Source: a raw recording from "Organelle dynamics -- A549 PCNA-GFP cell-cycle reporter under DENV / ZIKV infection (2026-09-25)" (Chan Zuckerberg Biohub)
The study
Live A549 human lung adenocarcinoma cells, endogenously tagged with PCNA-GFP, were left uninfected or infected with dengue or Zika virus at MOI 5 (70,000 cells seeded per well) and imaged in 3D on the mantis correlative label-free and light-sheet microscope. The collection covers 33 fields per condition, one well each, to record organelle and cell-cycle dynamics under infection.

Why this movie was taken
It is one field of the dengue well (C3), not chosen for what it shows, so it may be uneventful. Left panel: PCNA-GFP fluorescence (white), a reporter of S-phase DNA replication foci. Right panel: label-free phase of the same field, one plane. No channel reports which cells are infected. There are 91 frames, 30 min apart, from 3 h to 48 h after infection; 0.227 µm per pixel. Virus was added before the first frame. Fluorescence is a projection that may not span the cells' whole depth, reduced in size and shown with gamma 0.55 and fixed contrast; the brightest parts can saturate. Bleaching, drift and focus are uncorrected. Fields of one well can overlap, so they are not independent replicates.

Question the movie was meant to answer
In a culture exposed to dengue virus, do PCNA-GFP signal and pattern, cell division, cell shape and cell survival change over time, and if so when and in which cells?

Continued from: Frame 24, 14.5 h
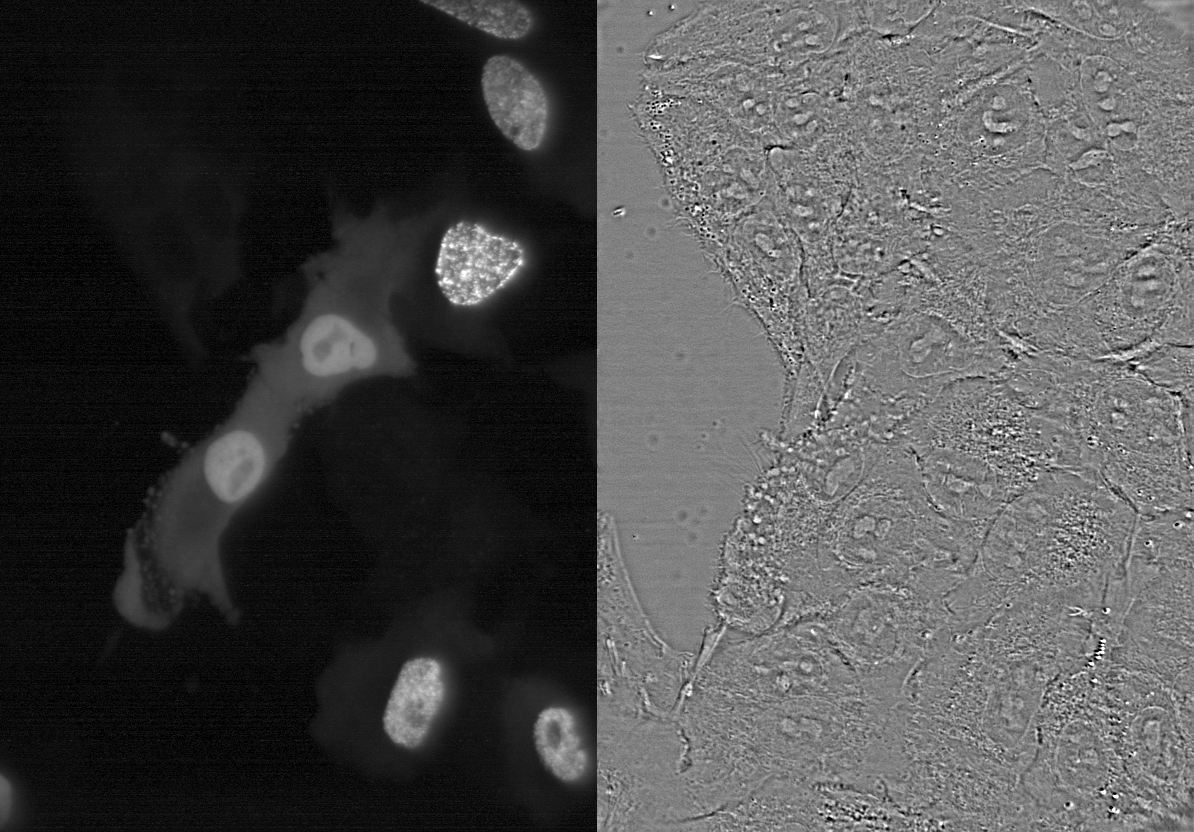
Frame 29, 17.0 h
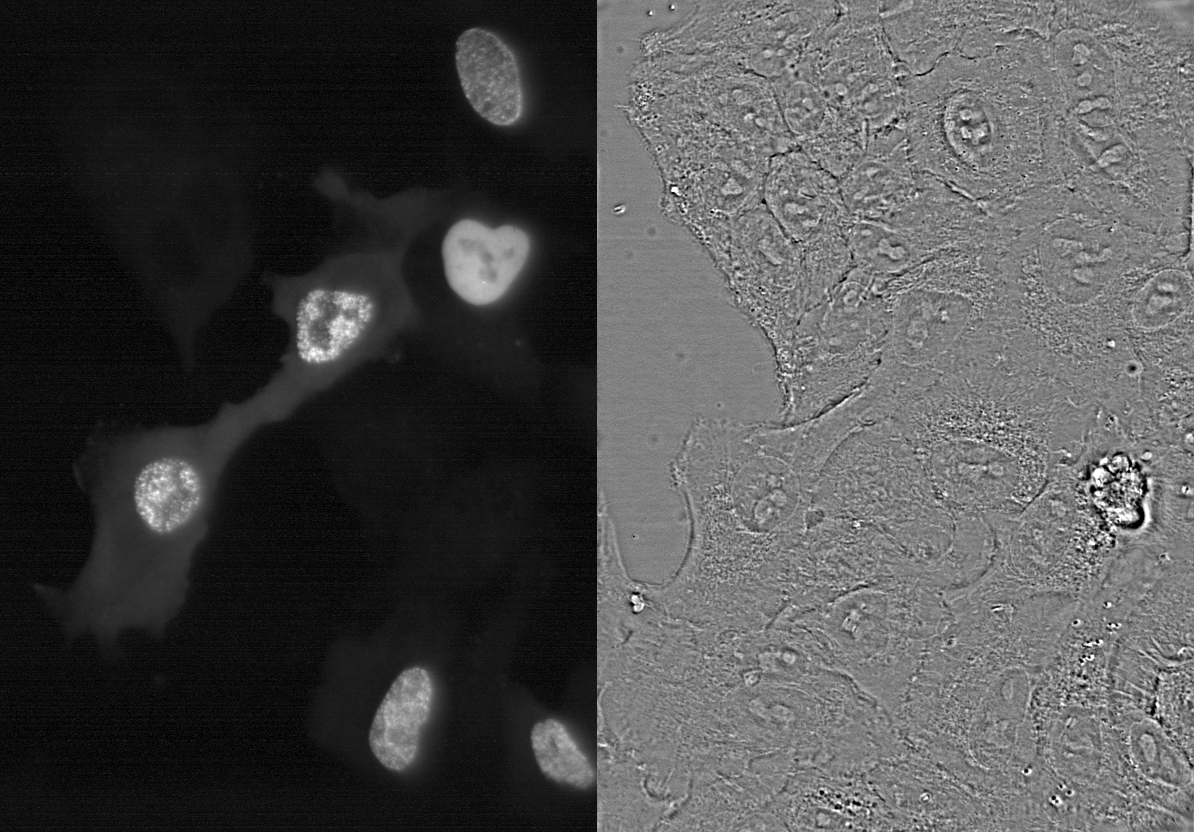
The first apparent death in this field occurs while replication continues elsewhere. A cell without obvious PCNA-GFP at the sheet's right side blebs and retracts by 15.0 h, then condenses into a granular body that never respreads by 17.0 h, unlike the mitotic cells. This is probably apoptosis, but dengue cannot be assigned as the cause.

The indented nucleus completes S phase. Its foci become large and separate by 16.0 h, thin sharply at 16.5 h and are gone by 17.0 h as PCNA refills the nucleoplasm, consistent with G2 entry. Its S phase lasted at least about 13 h.

Both daughters from the 12.0 h division now begin replicating, confirming G1: the inner by 15.5 h, the outer between 16.5 and 17.0 h, giving G1 lengths of about 3.5 and 4.5–5 h.

In the upper sheet, a cell contracts at 15.0 h and forms two joined bodies at 15.5 h, probably cytokinesis. A central cell's brief contraction at 16.5 h may be another mitosis.

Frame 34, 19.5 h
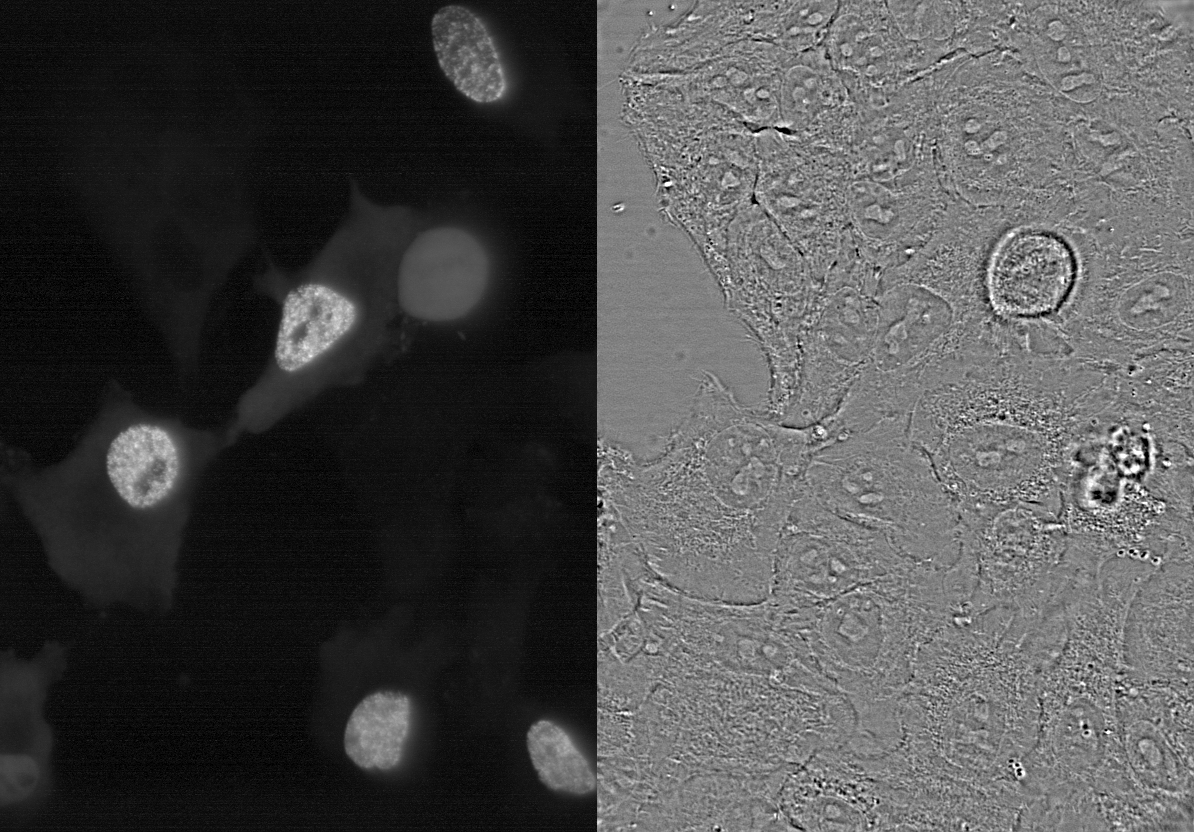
The indented cell enters mitosis, confirming the earlier G2 call. Its PCNA stays smooth around dark nucleoli through 19.0 h. By 19.5 h the cell is round and PCNA fills it evenly at lower intensity, with no nucleolar shadows, as expected after nuclear-envelope breakdown and nucleolar disassembly. Its G2 lasted about 2–2.5 h.

Beside the dead cell, a neighbour rounds at 18.0 h, forms two round bodies by 18.5 h and begins flattening by 19.0 h, so nearby death did not prevent its division. Both bodies contain faint PCNA-GFP, suggesting weak expression rather than none. The corpse fragments without respreading, further supporting death.

The daughters of the 12.0 h division fill with dense, fine foci, consistent with early S, while the band joining them narrows. The uppermost nucleus shows more distinct foci, suggesting mid S. The lower nucleus, textured through 17.0 h, is nearly smooth from 17.5 to 19.0 h and partly regains its texture at 19.5 h, while other replicating nuclei stay textured. Its foci probably became too fine or too few to resolve for about 2 h, rather than S phase ending, although a change in its height within the projection is possible. A cell with cytoplasmic PCNA enters at the lower left from 17.5 h, possibly a daughter of the G2 cell that left there.

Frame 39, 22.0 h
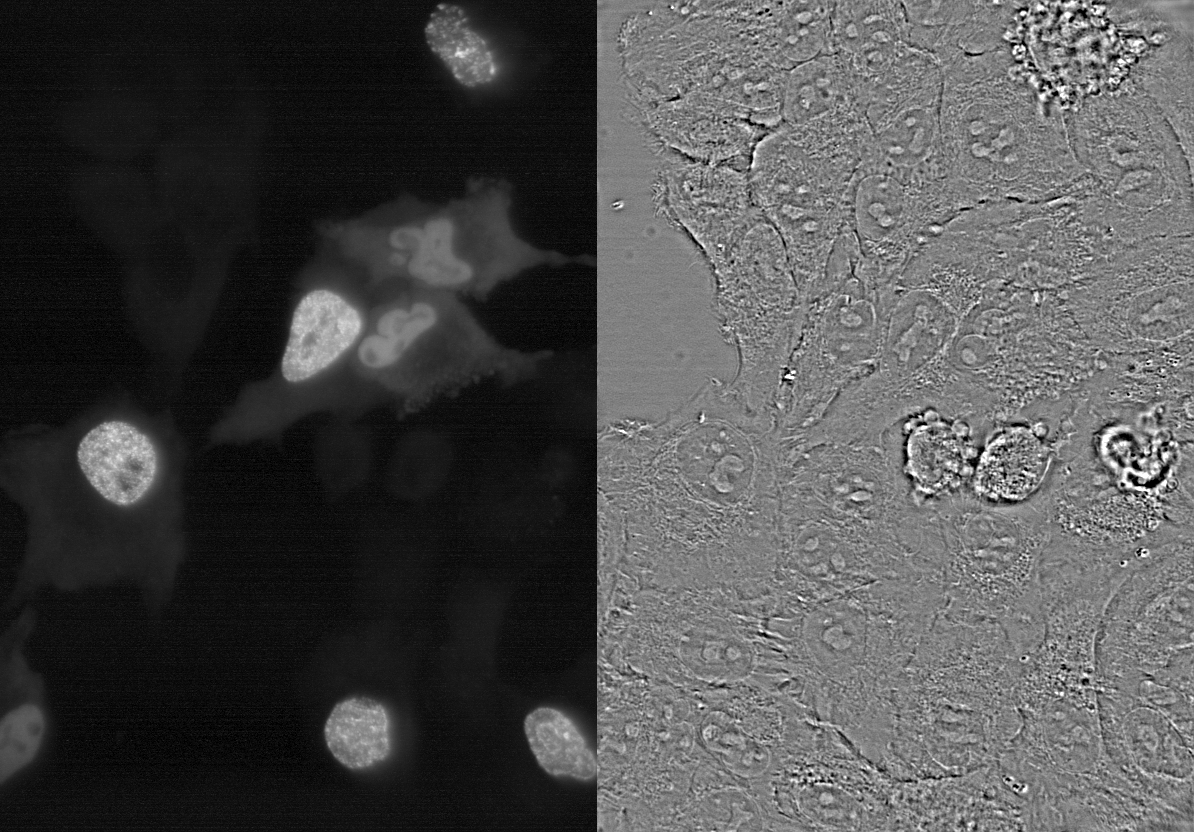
The uppermost PCNA-positive cell may be starting to die in late S phase. Its foci become fewer and larger through 21.5 h, as expected when the last heterochromatin is copied. At 22.0 h the cell abruptly contracts and blebs over its whole surface, yet its smaller, distorted nucleus still holds PCNA foci. A mitotic cell would have unloaded and dispersed PCNA, so early apoptosis is more likely, but respreading must be ruled out. Infection cannot be assigned as the cause.

The indented cell has divided by 20.0 h. Its daughters flatten by 20.5 h and slowly re-import PCNA into strongly lobed, focus-free G1 nuclei, perhaps because the envelope reassembled around unevenly gathered chromosomes.

Another weak PCNA-GFP expresser, near the corpse, contracts at 21.5 h and forms two bodies by 22.0 h, probably cytokinesis. The daughters of the 12.0 h division keep replicating; the band joining them parts around 20.5 h, through late abscission or simple loss of contact.

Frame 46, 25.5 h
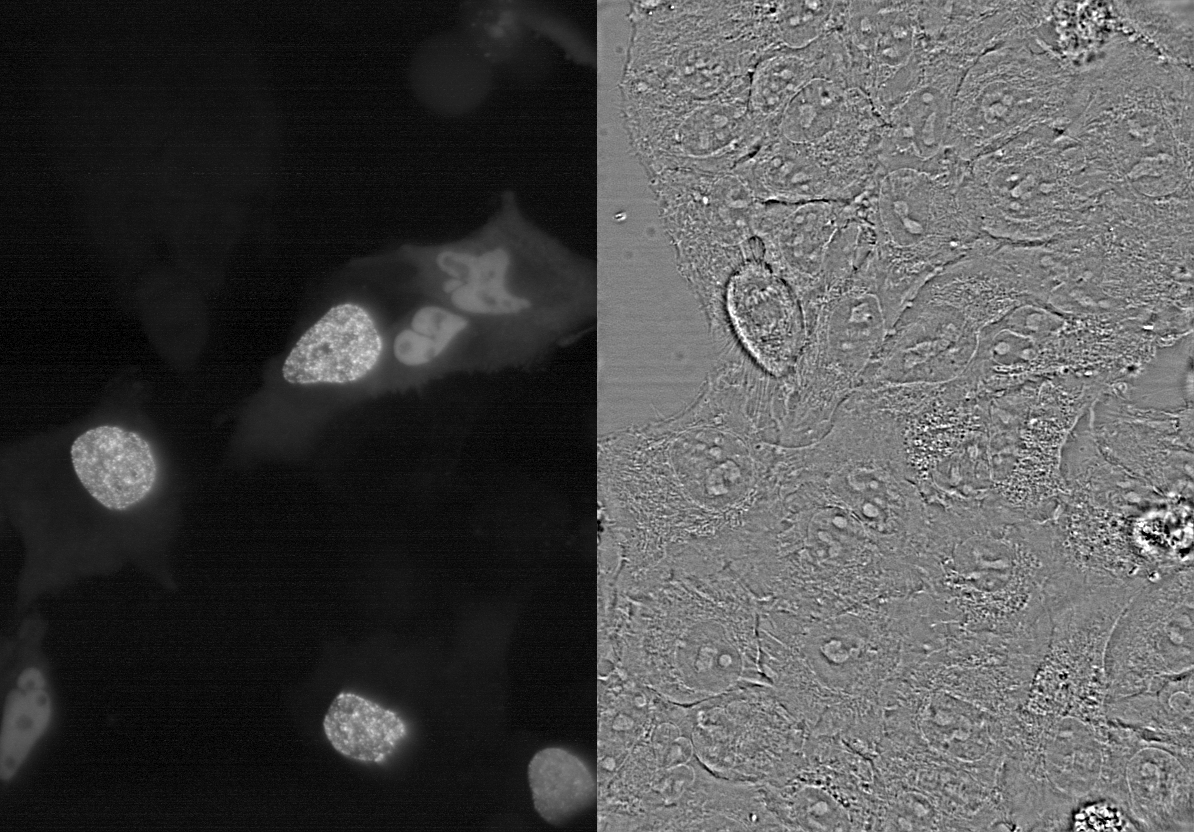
The uppermost PCNA-positive cell has died, supporting the apoptosis reading at 22.0 h. It never respreads: its nuclear PCNA becomes irregular by 22.5 h and loses its foci, leaving a faint, swollen body beside granular debris by 25.0–25.5 h. Membrane rupture, as in secondary necrosis, would explain the PCNA loss. It began dying with replication foci present, but neither replication stress nor dengue can be identified as the cause.

Other cells are probably dying too. Blebbing bodies appear at the lower right edge at 23.5 h and at the right edge at 24.0 h; both leave the view, and bare substrate opens near the second by 25.0 h. Division continues beside them: below the corpse a cell contracts at 23.5 h, cleaves into two by 24.0 h and has two interphase nuclei by 25.0 h.

Elsewhere S phase advances. The inner daughter of the 12.0 h division loses much of its texture from 22.0 to 24.0 h, then shows bright foci and a beaded rim from 24.5 h, consistent with mid S. The lower nucleus gains coarse foci, while the lower-right one becomes smoother without passing through late-S clusters, so it may be entering G2 or stopping replication early. The lobed sisters remain focus-free, so their G1 already exceeds 5 h. The two bodies near the old corpse flatten by 23.0 h, supporting cytokinesis. At 25.5 h a free-edge cell contracts, perhaps entering mitosis.

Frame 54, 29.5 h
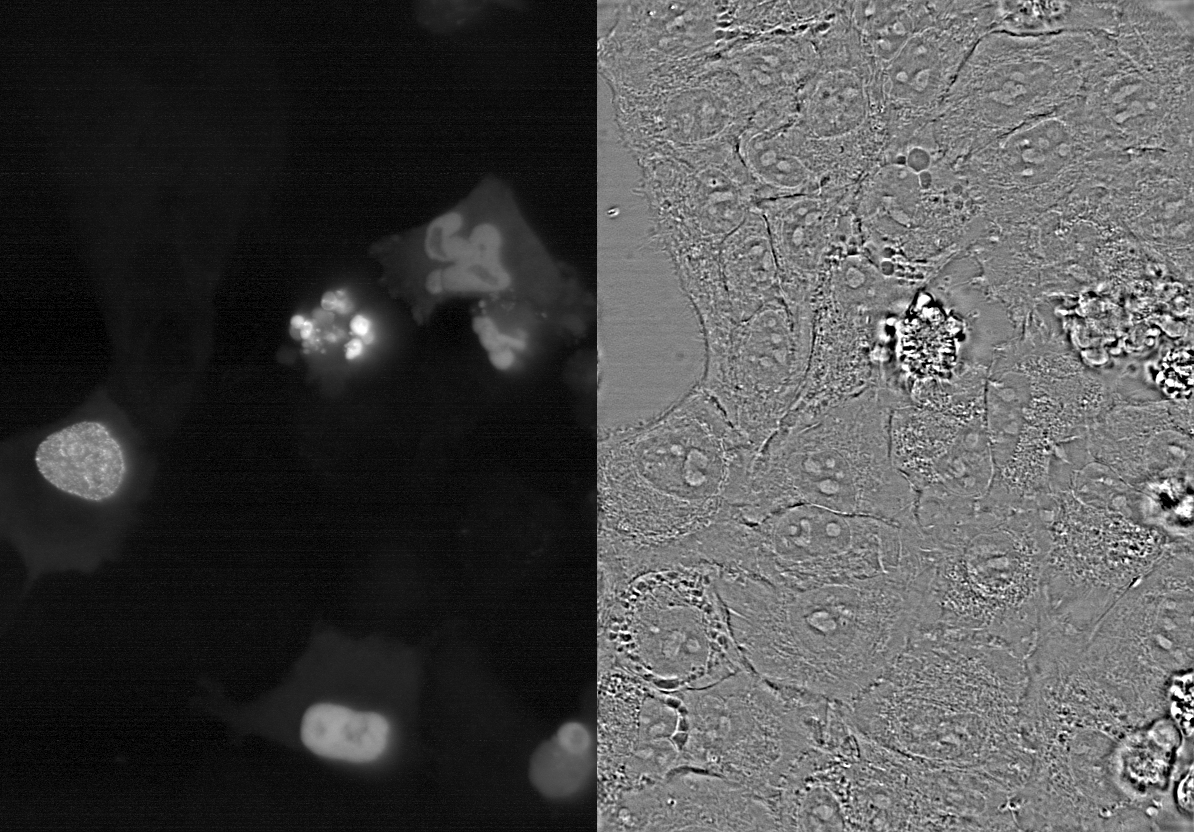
Apoptosis is now reaching PCNA-positive cells in different cycle states. The lower-right cell goes first: its nucleus shrinks to about half its area between 25.5 and 26.0 h as the cell blebs, after losing replication texture without late-S clusters. The replicating cell beside the lobed sisters, probably the inner daughter of the 12.0 h division, has vacuoles in its cytoplasm by 27.0 h, loses most foci by 27.5 h and is nearly smooth and indented by 28.0 h. It either completed S phase or shut replication down early. By 28.5 h its nucleus has shrunk and become lumpy and the whole cell blebs; by 29.0 h the nucleus has broken into bright PCNA-filled balls, indicating apoptotic fragmentation rather than mitosis.

The compact lobed sister, still focus-free at 29.0 h, fragments and blebs by 29.5 h, so active replication is not required for death. Its strongly lobed sibling survives without foci. Clustered deaths fit advancing dengue injury, but phototoxicity or mitotic damage remain possible.

Other cells still cycle. The lower nucleus resolves coarse late-S foci that are nearly gone at 28.0 h and absent by 28.5 h, probably entering G2 after about 17 h of S phase, while the left nucleus smooths briefly at 28.0–28.5 h and then develops a beaded rim, suggesting mid S. The contracted free-edge cell had flattened by 26.0 h. Neighbours above the dying cell fill with vacuoles by 28.5 h and a lower-left cell by 29.5 h, possibly from stress.

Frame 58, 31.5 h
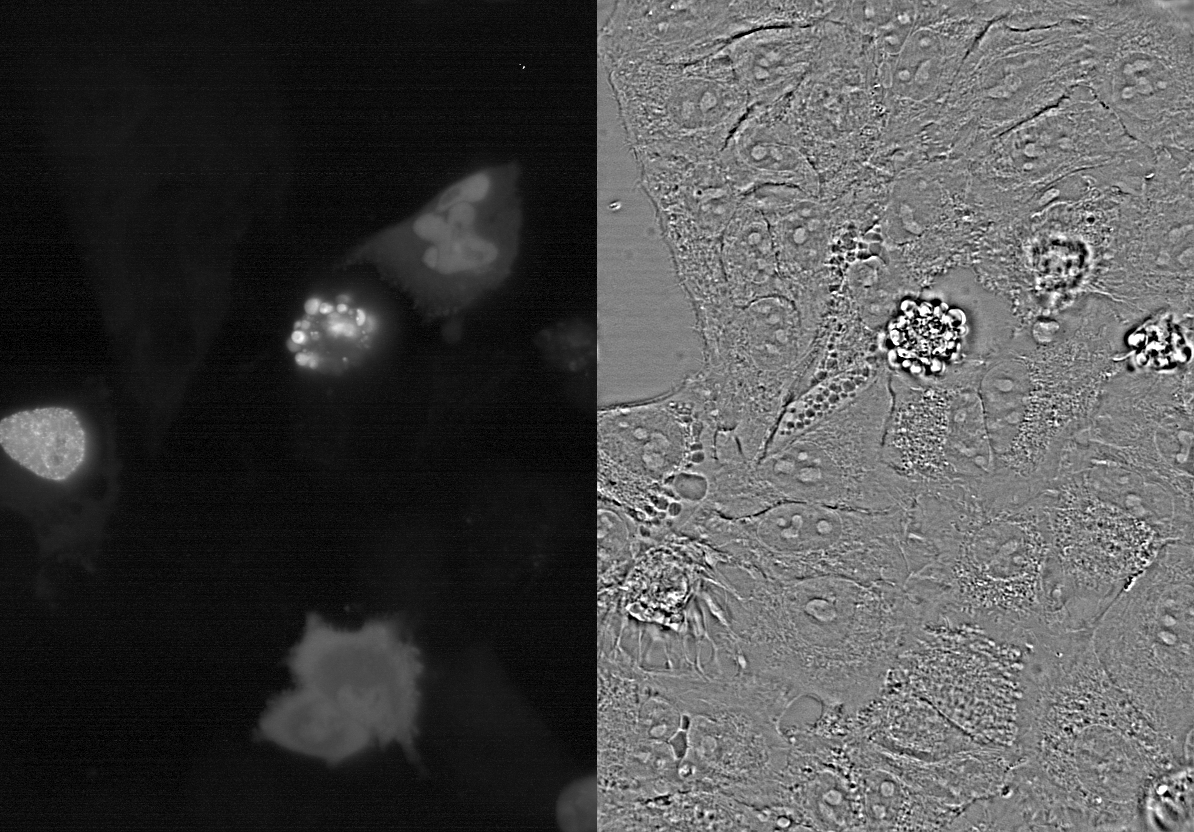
Cell division continues alongside death. The lower PCNA-positive cell enters mitosis, confirming the earlier G2 call: by 30.0 h its PCNA has spread evenly through the contracted cell, probably after nuclear-envelope breakdown, giving a G2 of about 2 h. Two daughters are present by 30.5 h and spread with ruffled edges by 31.0 h. PCNA is still largely cytoplasmic at 31.5 h, so nuclear import has barely resumed.

The left nucleus keeps its foci and beaded rim, consistent with ongoing mid S, although vacuoles now crowd its cytoplasm. A central elongated cell also fills with vacuoles. Flavivirus-induced swelling of ER or endosomes is possible, but infection is unmarked. The lower-left vacuolated cell appears to contract onto retraction fibers by 31.5 h; mitosis and early death cannot yet be separated.

The apoptotic inner daughter remains fragmented. The compact sister's remnant loses most PCNA, probably through membrane leakage; its debris appears to lie over the surviving lobed sibling, which remains spread and focus-free.

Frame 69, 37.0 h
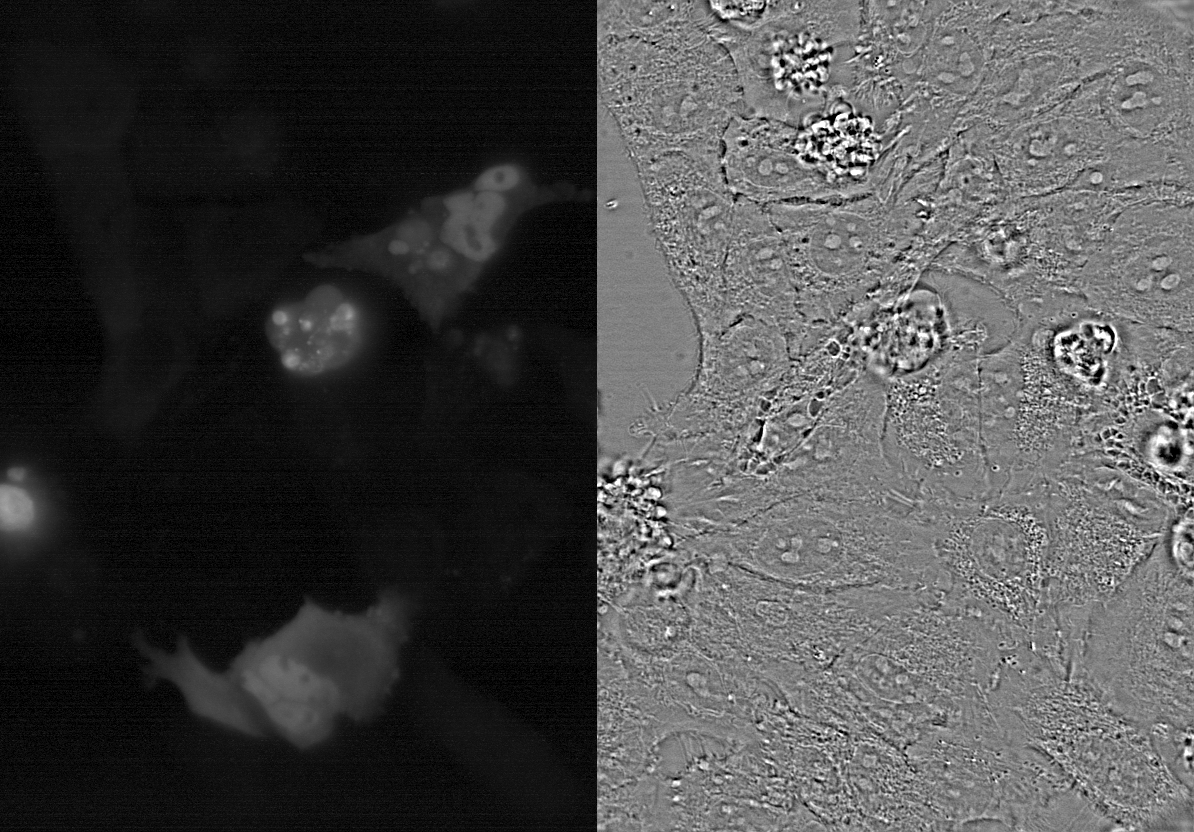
Apoptosis is spreading through the field and now reaches a cell that had just finished replicating. The left nucleus loses its beaded rim and foci by 33.5 h and is smooth by 34.0 h, consistent with clamp unloading and G2 entry. If this is the outer daughter that began replicating at 17.0 h, its S phase lasted about 16.5 h. By 37.0 h the cell blebs heavily, and its PCNA remains in a compact nuclear body with a separate ball. Mitosis would disperse PCNA through the cell, so apoptosis is likelier, though the cell is partly outside the field.

The lower-left vacuolated cell shrinks to debris beside a swollen bleb by 32.5 h, favoring death. In the upper sheet, a cell rounds at 34.0–34.5 h and two flattening bodies lie there at 35.0 h, probably new daughters. The same place blebs violently at 36.0 h and holds two blebbing bodies from 36.5 h, so both daughters may have died within about 2 h of division, though a dying neighbour cannot be excluded. The fragmented inner daughter swells and dims, probably through secondary necrosis.

The lobed sibling survives without foci about 17 h after division, suggesting prolonged G1 or arrest. The cells from the 30.5 h division have lobed nuclear profiles and still hold much cytoplasmic PCNA, perhaps reflecting defective nuclear reassembly. Dengue injury is plausible, but infection remains unmarked.

